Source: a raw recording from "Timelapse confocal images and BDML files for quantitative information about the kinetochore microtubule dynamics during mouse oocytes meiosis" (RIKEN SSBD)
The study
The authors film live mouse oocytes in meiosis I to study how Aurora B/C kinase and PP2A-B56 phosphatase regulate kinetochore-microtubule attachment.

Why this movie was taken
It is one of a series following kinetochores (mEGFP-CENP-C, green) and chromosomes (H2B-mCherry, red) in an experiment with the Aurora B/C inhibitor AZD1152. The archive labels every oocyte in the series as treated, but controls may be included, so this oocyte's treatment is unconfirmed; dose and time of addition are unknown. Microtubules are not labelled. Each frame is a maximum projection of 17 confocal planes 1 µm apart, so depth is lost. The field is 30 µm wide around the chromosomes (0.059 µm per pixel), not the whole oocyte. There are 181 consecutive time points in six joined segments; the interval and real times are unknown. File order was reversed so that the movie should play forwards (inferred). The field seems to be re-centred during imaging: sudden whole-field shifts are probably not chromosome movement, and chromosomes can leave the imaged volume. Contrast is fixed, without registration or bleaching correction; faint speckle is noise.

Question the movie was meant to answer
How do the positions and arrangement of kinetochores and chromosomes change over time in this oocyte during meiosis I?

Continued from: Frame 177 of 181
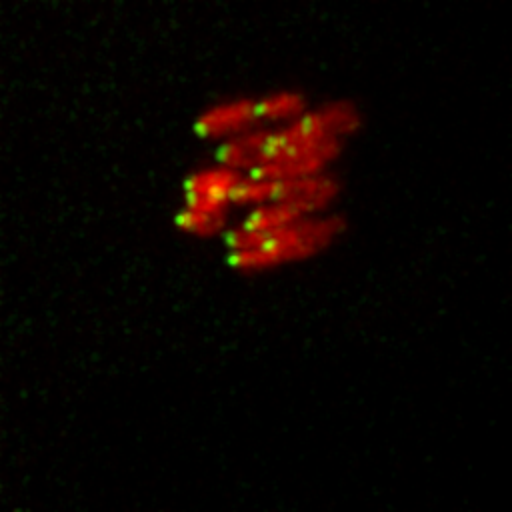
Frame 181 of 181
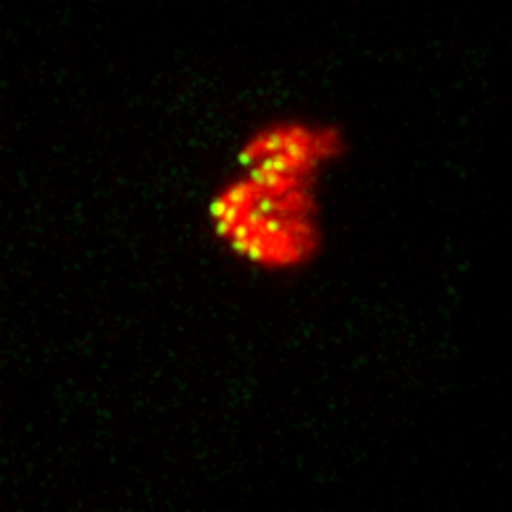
The oocyte is gathering the homologue set still in view into a compact mass, consistent with late anaphase I passing toward telophase I. The set shrank steadily from about 11 × 10 µm to 8 × 8.5 µm. Its finger-like H2B arms shortened and closed up, merging largely by frame 180, while H2B brightened as chromatin overlapped or packed more densely. Tilting could contribute, but narrowing in both directions suggests real clustering.

Rearward kinetochores also caught up: the CENP-C focus behind the brightest chromatin closed from about 1.6 to 0.5 µm behind the leaders by frame 179, and the set's front-to-back kinetochore spread fell from about 7 to 4.5–5 µm. Shortening kinetochore microtubules converging on one pole would explain this.

About 17 foci are resolvable, but overlap and possible sister pairs prevent checking for the expected 20 chromosomes. The sister set and any polar body remain out of view, so segregation accuracy and Aurora B/C status stay unresolved.

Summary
Bivalents, each two homologues joined by crossovers and cohesion, must be pulled toward opposite poles before they separate. This oocyte did this with repeated corrections. Times are frame numbers because the interval is unknown.

At frame 1, CENP-C foci were clustered around a chromatin shell, probably perinucleolar. The shell collapsed abruptly between frames 13 and 14, probably after nuclear envelope breakdown, and chromatin condensed. Individual bivalents resolved over frames 19–73, mostly with kinetochores facing a shared centre and arms outward, as if around an unlabelled microtubule mass. Kinetochore spacing fluctuated, consistent with labile attachments.

The ring loosened by frame 88. Bivalents then stretched in parallel from about frame 89 and formed a broad band by 107, implying a bipolar spindle. Individual bivalents left and rejoined the band until about 150. Homologues separated abruptly between frames 172 and 173, so separase had probably cleaved arm cohesin. The set still in view compacted by frame 181, approaching telophase.

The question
The movie answers the descriptive question clearly until early anaphase, then partly. Kinetochores went from clustered (frame 1) to inward-facing on ringed bivalents (38, 73), then to opposite flanks of stretched bivalents (94–127), with excursions (108–150). They then led homologues apart (173–176). Projection, overlap and tilting limit exact pairings and distances. From frame 177 one set was out of view, so segregation accuracy and polar body extrusion cannot be judged.

It does not show what Aurora B/C or PP2A-B56 does. Treatment is unconfirmed and microtubules are unlabelled. Two other oocytes of the series, also of unconfirmed treatment, took about 127 and 146 frames from shell collapse to anaphase, against about 159 here, so there is no sign of hurried division if their intervals match. Recovery of misattached bivalents argues against complete loss of error correction, but not against partial inhibition.

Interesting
1. Two bivalents went 12–17 µm toward one pole and turned their kinetochores toward the band by frame 118. One stretched into it by 124. The other appeared to slide past the band's end to the opposite side (126–128) and back (133–136) before rejoining by 150. They may have circled a pole, and the second may have been released and recaptured by alternate poles. The excursions are clear; the mechanism is a guess. Imaging labelled microtubules and poles in 3D would test it.

2. Stretching began in the crowded group (frames 89–94) while isolated bivalents remained one-sided. In mouse oocytes, chromosomes moving to the inner region of the spindle equator stretch earlier than outer ones [PMC12457643], so the group may have lain there; crowding itself is another possibility. Confidence is low to moderate. Tracking bivalents with labelled spindles across many oocytes would distinguish these.

3. Anaphase began with the band still ragged (three bivalents bulging at frame 172), and chromatin with two foci lagged at 173, apparently joining one set. This could be co-segregating homologues, or one homologue with split sister kinetochores. The lag is fairly certain; missegregation is not. Counting chromosomes in the egg and polar body, with checkpoint reporters such as Mad2, would test this.

